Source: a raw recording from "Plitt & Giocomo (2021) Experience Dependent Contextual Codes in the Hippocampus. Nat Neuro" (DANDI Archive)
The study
Head-fixed mice run virtual linear tracks whose appearance can be blended between two extremes (morph 0 and 1) while hippocampal CA1 is imaged by two-photon microscopy through an implanted cannula. The authors ask how prior experience shapes CA1 coding of position and context.

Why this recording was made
It is one of many sessions, not chosen for its content. Male mouse R2 (CaMKII-cre) is from the rare morph group, trained largely on the extremes. Excitatory neurons express GCaMP6f, brighter as calcium rises with firing. Left: fluorescence. Right: same field, rise above each pixel's clip median divided by local noise; bright spots are active cells, fine speckle is noise. The clip runs 0 to 44.95 s in 140 frames, about 0.32 s apart; scale not recorded. All laps are nominal morph 1: lap 21 ends at 1.0 s; laps 22 to 24 span 2.8-15.5, 17.5-31.0 and 33.0-45.0 s. Rewards: 10.7, 26.4 and 38.7 s; licking: 6.8-12.8, 21.2-27.9 and 38.7-41.1 s. Five raw frames are averaged per frame, pixels binned 2x2, frames aligned and smoothed over neighbours, so brief events are blurred; steadily active cells may be missed at right.
Question: which cells brighten, when and where, and does this relate to laps, position, running or reward?

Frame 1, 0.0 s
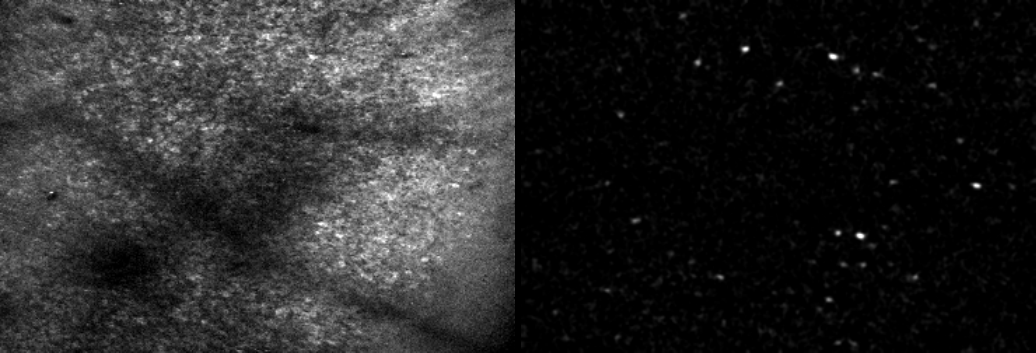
The field is a sheet of mouse CA1 pyramidal neurons, packed closely enough that their GCaMP6f fluorescence forms a fine grain. Dark, branching bands cross it, probably shadows of overlying blood vessels or places where the cell layer leaves the focal plane, so silence there means little. In CA1 generally, each pyramidal cell combines CA3 and entorhinal input, and a minority become place cells, firing over a limited stretch of a given track. Spikes open voltage-gated calcium channels, and GCaMP6f brightens quickly but fades over hundreds of milliseconds, so each bright soma reports recent firing. With every lap here nominally morph 1, the recording can test whether the same cells return at the same point of successive laps, or instead follow reward and licking, but not how context changes the code.

The mouse is now in the last second of lap 21, and activity is sparse: about four somata stand well above their own baselines, with a scatter of weaker ones. The strong cells are spread across the sheet rather than clustered, and one has a dimmer active neighbour, as expected where neighbouring CA1 cells need not share place fields. They could be end-of-track cells, but one moment cannot separate position from running or chance firing.

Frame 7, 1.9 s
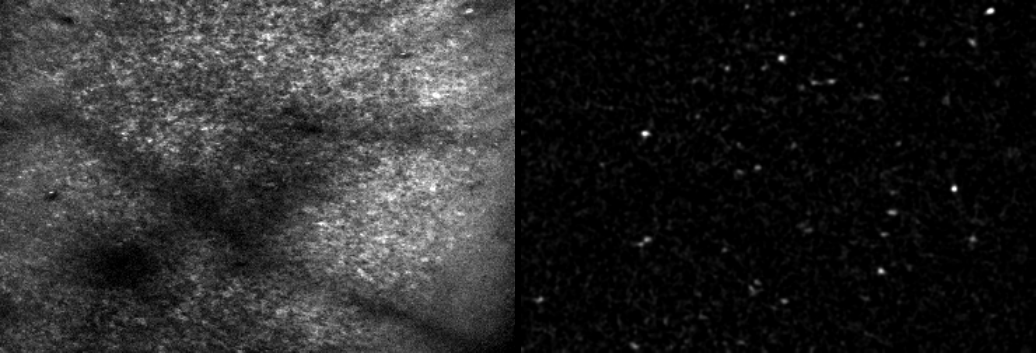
The active set has turned over almost completely as the mouse passes from the end of lap 21 into the gap before lap 22. The four strong cells begin to dim at different times and are weak or gone by about 1.0 s, consistent with firing having stopped and GCaMP6f calcium clearing, though frame averaging blurs the timing. As they fade, a second group lights up: two cells close to one of the earlier ones peak around 0.6-1.3 s, straddling the lap end, then dim. By 1.9 s a third, scattered group is bright; one of its members had been climbing since 1.3 s. A short row of faint neighbouring spots lights with it, more likely adjacent active cells than tissue motion.

This staggered handover resembles place cells passing activity along the end of the track, with the last group perhaps driven by the between-lap period. The mouse ran at a steady 50 cm/s or so throughout, so a change in speed is an unlikely cause, although unrelated firing is possible. Recurrence near 15.5 and 31.0 s would favour a lap-locked sequence.

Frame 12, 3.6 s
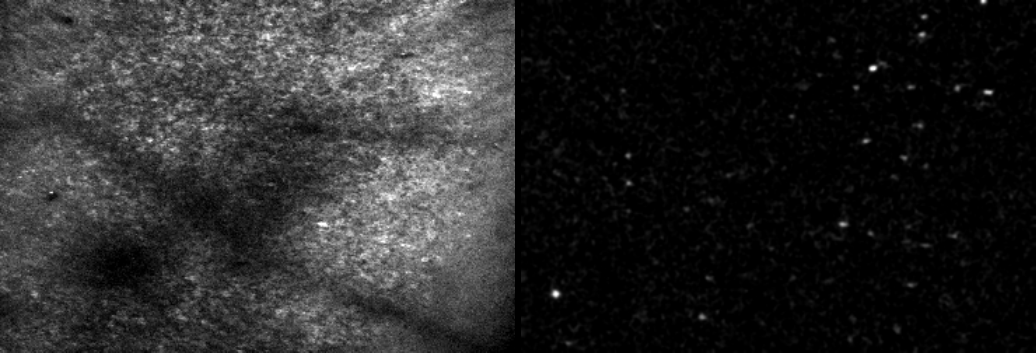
The start of lap 22 at 2.8 s coincides with another change of active CA1 cells. Several cells of the between-lap group stay bright through 2.6 s, then drop together by 2.9 s and are essentially gone by 3.2 s, although one had already faded by 2.3 s. A different set rises from 2.9 s: two near one another brighten at 2.9-3.2 s, while another, far across the sheet, becomes strong only at 3.6 s. One cell bridges the two sets, climbing from 2.3 s, before the lap, and fading by 3.6 s.

The shared drop suggests that a common input changed, perhaps the visual scene as the track appeared, while the staggered rises would suit place cells with successive fields near the start. The mouse was already running at about 50 cm/s before and after the lap began, so running onset cannot be the cause, and no licking or reward occurs here. Return of these cells just after 17.5 and 33.0 s would support position.

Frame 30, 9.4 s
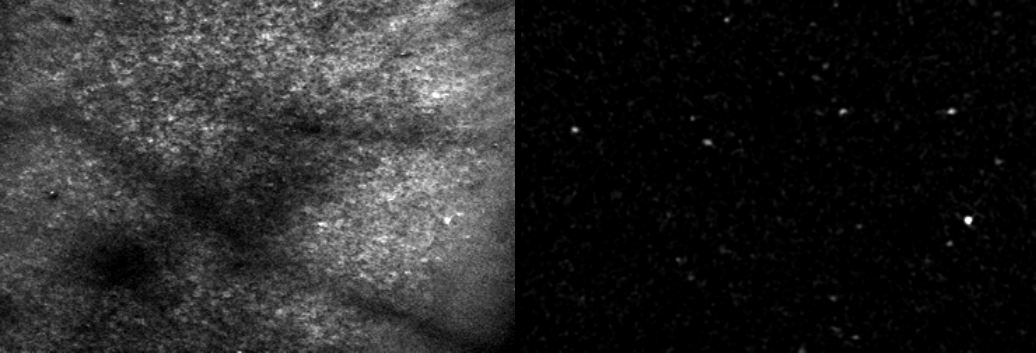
CA1 keeps handing activity to new cells as the mouse runs into lap 22. The two brightest start-of-lap cells are gone by 4.5 s, suggesting brief firing near the track start. Two other well-separated cells are already active at 4.5 s, strong at 5.5 s and weak or gone by 6.5 s. A cell at the field margin rises at 6.5 s, peaks near 7.4 s and is gone by 9.4 s, though slight tissue motion could affect a cell there. Another cell is faint at 8.4 s and the brightest of all by 9.4 s.

Staggered rises lasting one to two seconds suit place fields crossed in turn. Licking starts at 6.8 s without broad recruitment. The margin cell had begun rising before it, and the 9.4 s cell leads reward by over a second, so reward delivery cannot explain it; position, anticipation or running could. Lap 24, where licking starts only at reward, may help separate place from licking.

One soma bright at 3.6 s remains intermittently detectable through 8.4 s, so not every active cell is tightly tuned.

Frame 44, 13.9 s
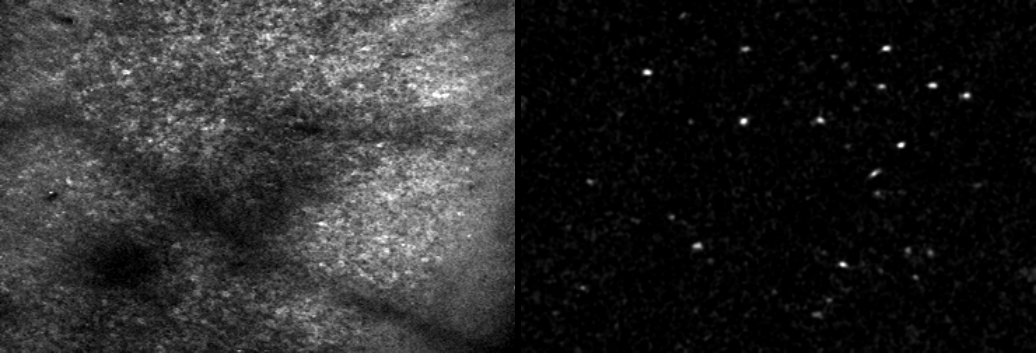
CA1 recruits a broad, brief set of cells just before reward. At 9.4 s only about five cells are strong; by 10.3-10.7 s some 18-20 are, scattered across the sheet, and by 11.3 s about seven remain. Most of these rise at 9.7-10.3 s, before the 10.7 s reward, so delivery cannot have started the wave. The mouse was slowing, from about 30 cm/s to a mean of 9 cm/s over 10-12 s, and had been licking since 6.8 s. Fields near the stopping place, anticipation or a burst of shared firing as it slowed could each explain this.

Individual cells differ. The strong 9.4 s cell is fading at 10.0 s and gone by 11.0 s. A cell far across the sheet does the opposite, faint at 9.4 s and strong through 11.0 s. A few become bright only at 10.7-11.0 s and could be reward-responsive, or simply have fields there. Another soma stays active from 10.3 to 12.3 s, as if the mouse lingered in its field.

After the dip at 11.3 s activity is moderate, neither silent nor synchronous. Once licking stops at 12.8 s and the mouse runs again (33 cm/s, then 50), new cells rise from 13.3 s, and by 13.9 s about eight are strong and widely spread. Resumed running into late-track fields is the likeliest cause. Recurrence before 31.0 and 45.0 s would favour position.

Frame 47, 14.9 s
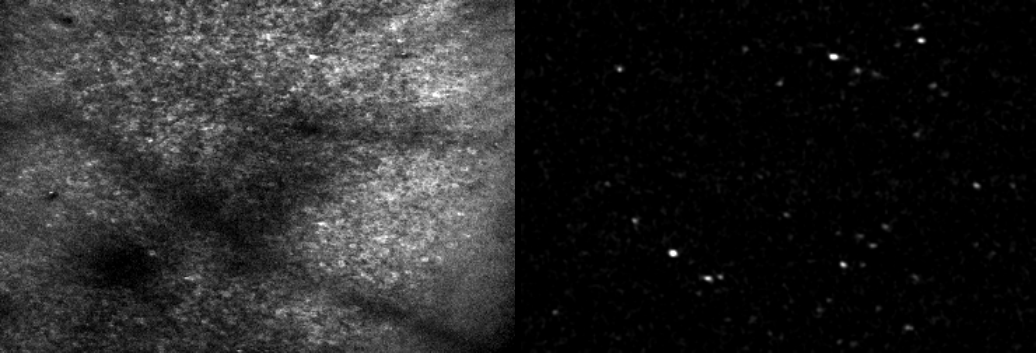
CA1 replaces the set of about eight cells seen at 13.9 s within roughly one second as the mouse nears the end of lap 22. The old cells drop out in steps: two of the strongest are already weak by 14.2 s, while several others hold until 14.2 s and fade by 14.6 s. One soma outlasts them, bright through 14.6 s and only dimmer at 14.9 s. A new cell becomes strong at 14.2 s and stays strong through 14.9 s. Far across the sheet, another soma and a nearby pair appear at 14.6 s and strengthen, and a further distant cell brightens sharply at 14.9 s.

Overlapping, staggered firing suits late-track place fields crossed quickly; the mouse was running at about 50 cm/s. Licking stopped at 12.8 s, so neither consumption nor reward delivery directly explains these rises.

Two of the strongest cells, the one that outlasts the old set and the one that appears at 14.2 s, lie at exactly the places of cells that were strong at the end of lap 21. These are therefore probably the same neurons returning at the same part of the track, which favours position over chance firing.

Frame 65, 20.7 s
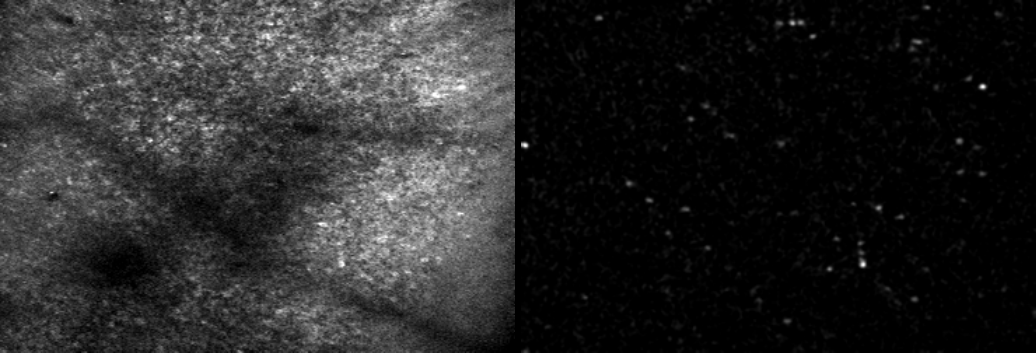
CA1 replays nearly the same succession of cells across this lap boundary as across the previous one. All the strong cells of 14.9 s are weak or gone by 15.8 s, just after lap 22 ends, and about four others are bright. In the gap, at 16.8 s, these have given way to another scattered set that includes a short row of neighbours. Cell by cell, the gap set lies at the same places as the set in the gap after lap 21: of 23 cells active then and 27 now, 16 are shared, where chance would give about two.

At 17.8 s, just after lap 23 starts, two neighbouring cells are strong, with others far across the sheet; the brighter members again match the start of lap 22. Two of the distant cells were already active in the gap, so the start is not a clean reset. The bright pair is lost by 18.8 s.

Farther into the lap, one soma stays bright from 18.8 to 19.7 s. Another surges by 19.7 s and is weaker at 20.7 s; it was active at about the same track position in lap 22, as a place field should be. With no licking or reward here and a steady speed of about 50 cm/s, lap-locked place and gap firing is the best explanation, although distance run or elapsed time would look the same.

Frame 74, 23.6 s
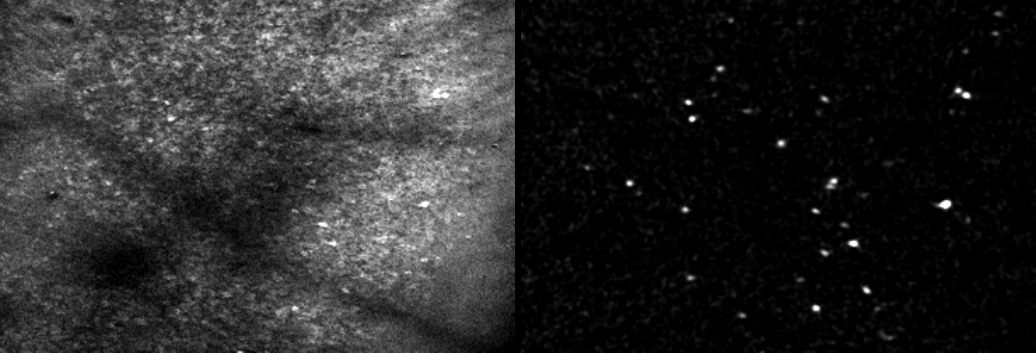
CA1 first repeats the place-cell order of lap 22 and then recruits a large, mostly unfamiliar set well before reward. A margin cell stays strong from 20.7 to 22.0 s and is gone by 22.6 s; it is the same soma that fired at this stretch of lap 22, near 200 cm. Another soma is strong at 21.3-21.7 s and fades by 22.6 s, while a neighbour peaks at 22.6-23.0 s. The cell that was brightest at 9.4 s returns at 22.0-23.3 s. Licking begins at 21.2 s without a prompt surge.

Between 23.0 and 23.6 s, many scattered somata brighten, including a close pair and one very bright cell, until about 20 are active. Of the strong cells at 22.6 s seven in ten had fired earlier in the clip, but at 23.6 s only about four of nineteen had, and only about five were active when the mouse crossed this part of lap 22. The map used on the previous lap is therefore being joined or replaced by other cells from roughly 270 cm on.

Reward is still almost three seconds away, so it cannot be the cause. The mouse was running throughout, at 36 and then 24 cm/s, so a burst during a pause is unlikely. Anticipation, or a change of internal state, could have driven the switch.

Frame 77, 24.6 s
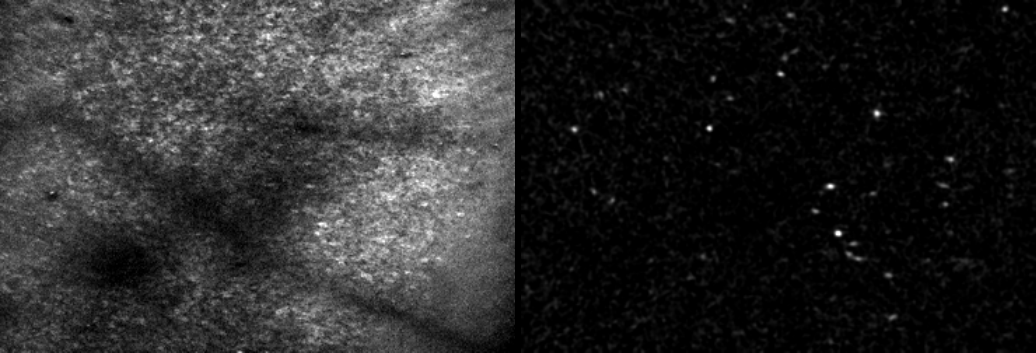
The broad CA1 recruitment proves brief: most of its cells fall silent within a second while licking continues and reward is still nearly two seconds away, so licking alone does not sustain it. Two well-separated cells drop out by 23.9 s, and the close pair near the field margin fades by 24.3 s. The very bright soma holds through 23.9 s and is only faint at 24.6 s. Such a large signal may simply take longer to clear, so unequal decay alone cannot rule out a shared burst.

New rises argue that a single burst is not the whole story. One soma among the fading cells is weak at 23.9 s and strong by 24.3 s, another farther off appears at 24.3 s, and a distant one becomes strong only at 24.6 s. In a tight pair, one cell fades while its immediate neighbour stays bright, so adjacent neurons follow separate time courses. Overlapping place fields fit this turnover, but a change in speed could also contribute.

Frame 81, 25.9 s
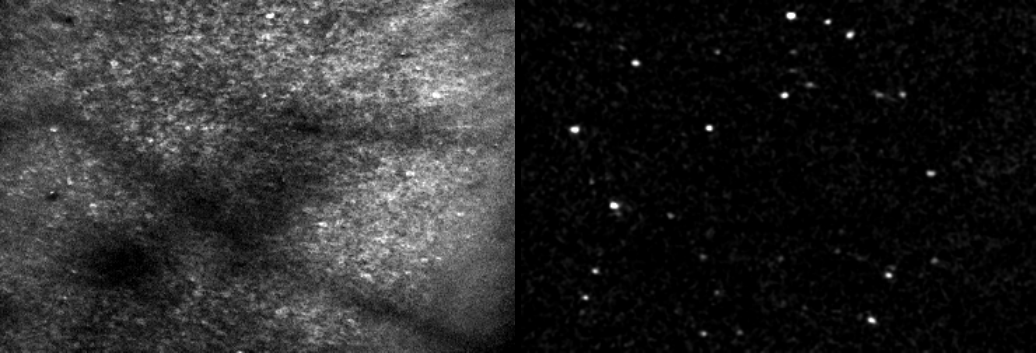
CA1 builds a second broad recruitment just before reward, out of mostly different cells from those in the wave at 23.6 s. The cells strong at 24.6 s fade first, most of them weak by 24.9 s and gone by 25.2 s. Three widely separated somata take over at 24.9 s and stay active through 25.9 s, though one is by then dimmer. Another is faint at 25.2 s, rises at 25.5 s and is strong by 25.9 s. More than a dozen cells are then active, including several newly bright ones.

All of this precedes the 26.4 s reward, so delivery cannot have triggered it, and licking has already been under way for over four seconds. One of the three lasting somata, and another cell that lights at 25.9 s, are the same cells that fired around the reward of lap 22. They now fire some 25-40 cm farther along the track, and reward is also later, at 368 rather than 331 cm. They therefore follow the approach to the reward or the slowing (from about 24 to 9 cm/s) better than a fixed place. In other mice some CA1 cells likewise keep their firing relative to a moved reward (PMC12229899). Most of the other cells active now were silent there in lap 22.

One soma fades almost to background by 25.2 s, then is strong again by 25.9 s, so it probably fired in two bouts.

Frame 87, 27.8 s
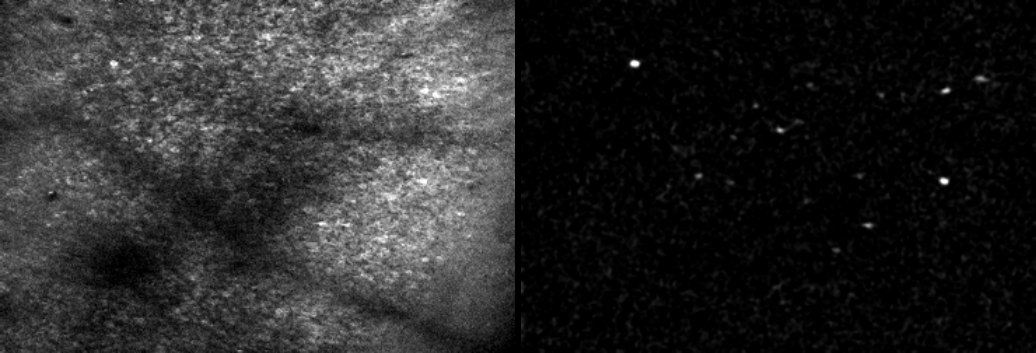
CA1 falls from broad recruitment to near silence around reward, more deeply than after the lap 22 reward. About 16 cells are strong at 25.9-26.2 s, 10 at 26.8 s and only four or five at 27.2-27.5 s, while the mouse slows to a mean of 9 cm/s. Most cells active at 25.9 s are already dimming by 26.2 s, before the 26.4 s reward, and weak or gone by 26.8 s. A margin cell peaks at 26.2-26.5 s, and a neighbouring pair stays visible until 26.8 s before fading.

One soma starts before reward and stays bright through 27.8 s. The same soma was active from just before to after the reward of lap 22, at an earlier track position, so it tracks the slowing or the reward period better than one place. Two distant cells follow delivery: one is faint at 26.5 s, strong at 26.8-27.2 s and faint again by 27.8 s; the other appears at 26.8 s, dims and is bright again at 27.8 s. These could respond to reward or consumption, or have fields just beyond it.

By 27.2-27.5 s only these three stand out, so continued licking alone does not sustain broad firing; loss of running drive is the likelier reason. Several weak, elongated signals appear at 27.8 s as licking ends; resumed movement might recruit these cells, or slightly shift the tissue.

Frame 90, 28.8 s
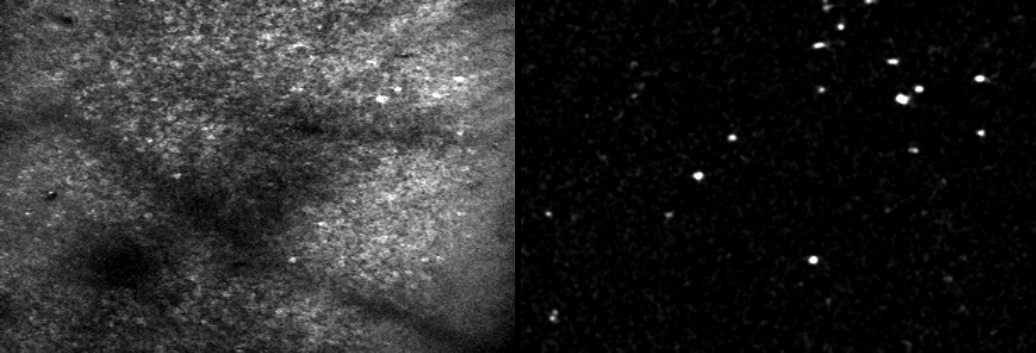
CA1 is recruited broadly again as the mouse stops licking and runs on, with about a dozen scattered somata replacing the few cells left from the reward period. The two strongest of those stay bright through 28.1 s, dim together by 28.5 s and are essentially gone by 28.8 s. Most of the new cells rise steeply between 28.1 and 28.5 s, including two near neighbours that then stay strong.

Lap 22 also gained cells within about a second after licking ended, and recorded speed rises here from 9 to about 28 cm/s, so leaving the reward site fits better than a fixed delay after delivery. The cells themselves are different, however. At 28.8 s the mouse is near 390 cm, the place it had reached at 13.9 s, yet the two sets of strong cells do not match. Resumed running may thus permit firing, while a changed map decides which cells fire.

A weak, elongated signal at 27.8 s becomes a very bright soma by 28.1 s with fine processes radiating from it, probably calcium-filled dendrites, so that one was a real cell and not tissue motion. It and another cell were faintly active just before licking stopped, so the handover had already begun.

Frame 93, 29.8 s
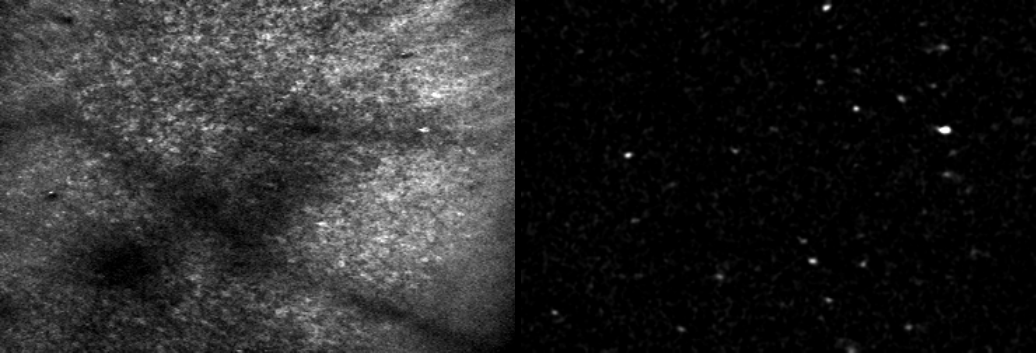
CA1 lets most of the post-licking group go within about a third of a second and hands over to a smaller set as the mouse nears the end of lap 23. About half a dozen scattered somata dim together by 29.1 s and are faint or gone by 29.4 s. That shared fall, after a shared rise, suggests a common influence such as the mouse's acceleration (from about 28 toward 41 cm/s) or a brief burst, as well as individual field exits.

The handover is still staggered. A distant soma holds through 29.1 s and is gone by 29.4 s. In the bright neighbouring pair, one cell fades early while the other stays strong until 29.4 s, though its larger signal may just take longer to clear. A margin cell becomes strong at 29.1 s, another soma appears at 29.4 s and is the brightest by 29.8 s, and a far-off cell joins then.

Lap 22 showed a similar wave and turnover after licking stopped, but in other cells; the soma brightest now had not fired strongly before in the clip. The timing recurs, then, without the same place cells.

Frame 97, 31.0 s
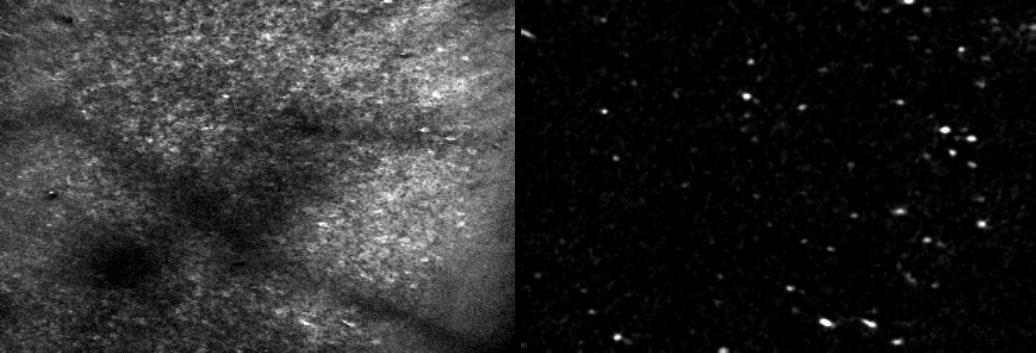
CA1 ends lap 23 with cells that did not mark the ends of laps 21 and 22. Three of the cells active at 29.8 s are weak or gone by 30.4 s, but the brightest soma persists to 31.0 s. Two close neighbours join it, one at 30.1 s and the other strongly by 30.4 s. This trio looks like the earlier lap-end groups only in spacing: it lies elsewhere in the sheet, and none of its members had fired strongly before. The four strongest end-of-track cells of laps 21 and 22 stay at baseline here, though the mouse runs the same last stretch of a nominally unchanged track.

The cell layer's background pattern is unchanged, so a focal shift is an unlikely reason; CA1 has probably switched to a different set of place cells for this part of the lap. No licking or reward occurs now, and the mouse is running at about 41 cm/s, so neither explains it.

Other cells keep separate schedules. A distant soma is strong from 30.4 to 30.7 s and then dims, while another rises at 30.1 s and is faint by 31.0 s. A further set brightens right at the lap end, taking the number of strong cells from about 11 at 29.8 s to 27. It includes two parallel, elongated signals, faint at 30.7 s and intense by 31.0 s, perhaps somata with proximal dendrite.

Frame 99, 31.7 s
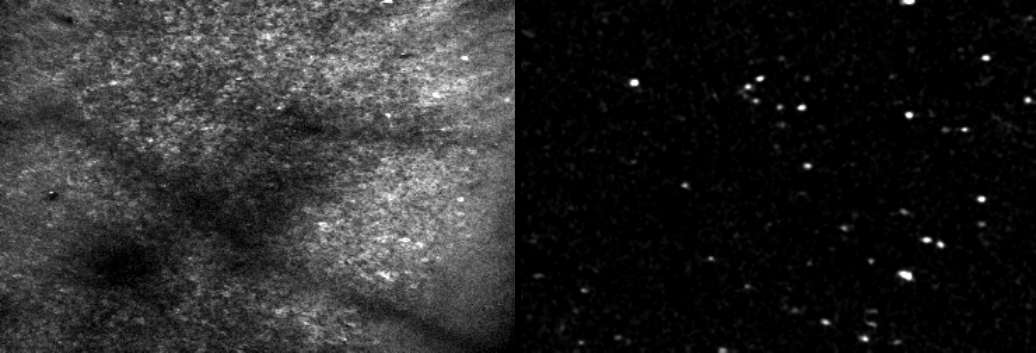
CA1 reaches its broadest recruitment so far as lap 23 gives way to the gap, with about 30 strong cells at 31.4 s where 10 or so is usual. In the soma with two close neighbours, two cells are already faint by 31.4 s, while the third is faint only by 31.7 s. Another cell beside them rises as they fade.

Many widely separated somata take over. Several are strong by 31.4 s, including a close pair in which one cell led, while others become strong only at 31.7 s. Elsewhere, one soma dims by 31.7 s while its near neighbour stays bright. A small cluster of neighbours also appears.

Almost none of these cells belong to the earlier gaps. The gaps after laps 21 and 22 shared most of their cells, but here only about one strong cell in 27 had fired earlier in the clip. The mouse runs through all three gaps at 40-50 cm/s without licking or reward, so neither running nor the disappearance of the track can by itself account for this set. The different map that appeared during lap 23 has carried over the lap boundary.

The two elongated signals keep their shape at 31.4 s among round neighbours and then fade, so somata with proximal dendrite seem likelier than motion.

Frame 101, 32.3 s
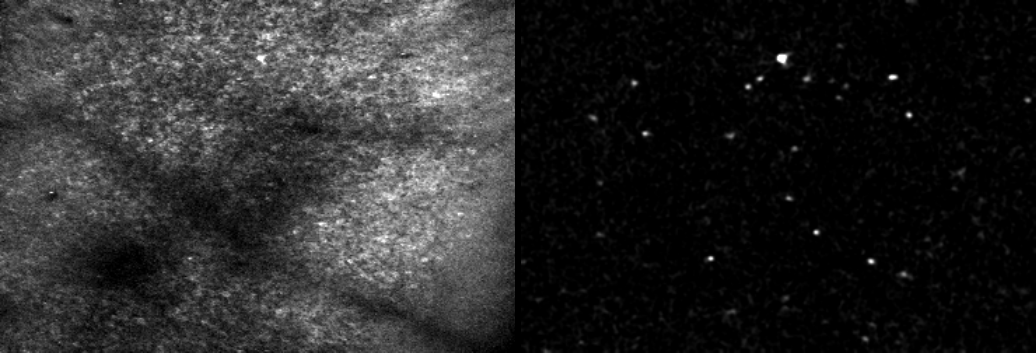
CA1 swaps most of its gap group for a smaller set about a second after lap 23 ends and 0.7 s before lap 24 begins, and with it some familiar cells come back. Several early gap cells weaken by 32.0 s. Others, including two members of the small cluster, hold until then and dim by 32.3 s. Strong cells fall from 30 at 31.4 s to 16.

The replacements have separate histories. Two distant somata, faint at 31.7 s, are strong by 32.0 s and persist. The strongest goes from near background to very bright by 32.0 s, and lies exactly where a leading gap cell fired after lap 21 and, more weakly, after lap 22. A second cell shared by both earlier gaps brightens with it, while the rest are mostly new. The usual map thus starts to return here, within the gap and in a mixed set.

Track onset cannot cause this change, and with no licking or reward, consumption cannot either. Elapsed time, distance run or an internal change of state could. The strongest soma is larger at 32.3 s with short extensions, probably calcium-filled proximal dendrites after a burst or sustained firing.

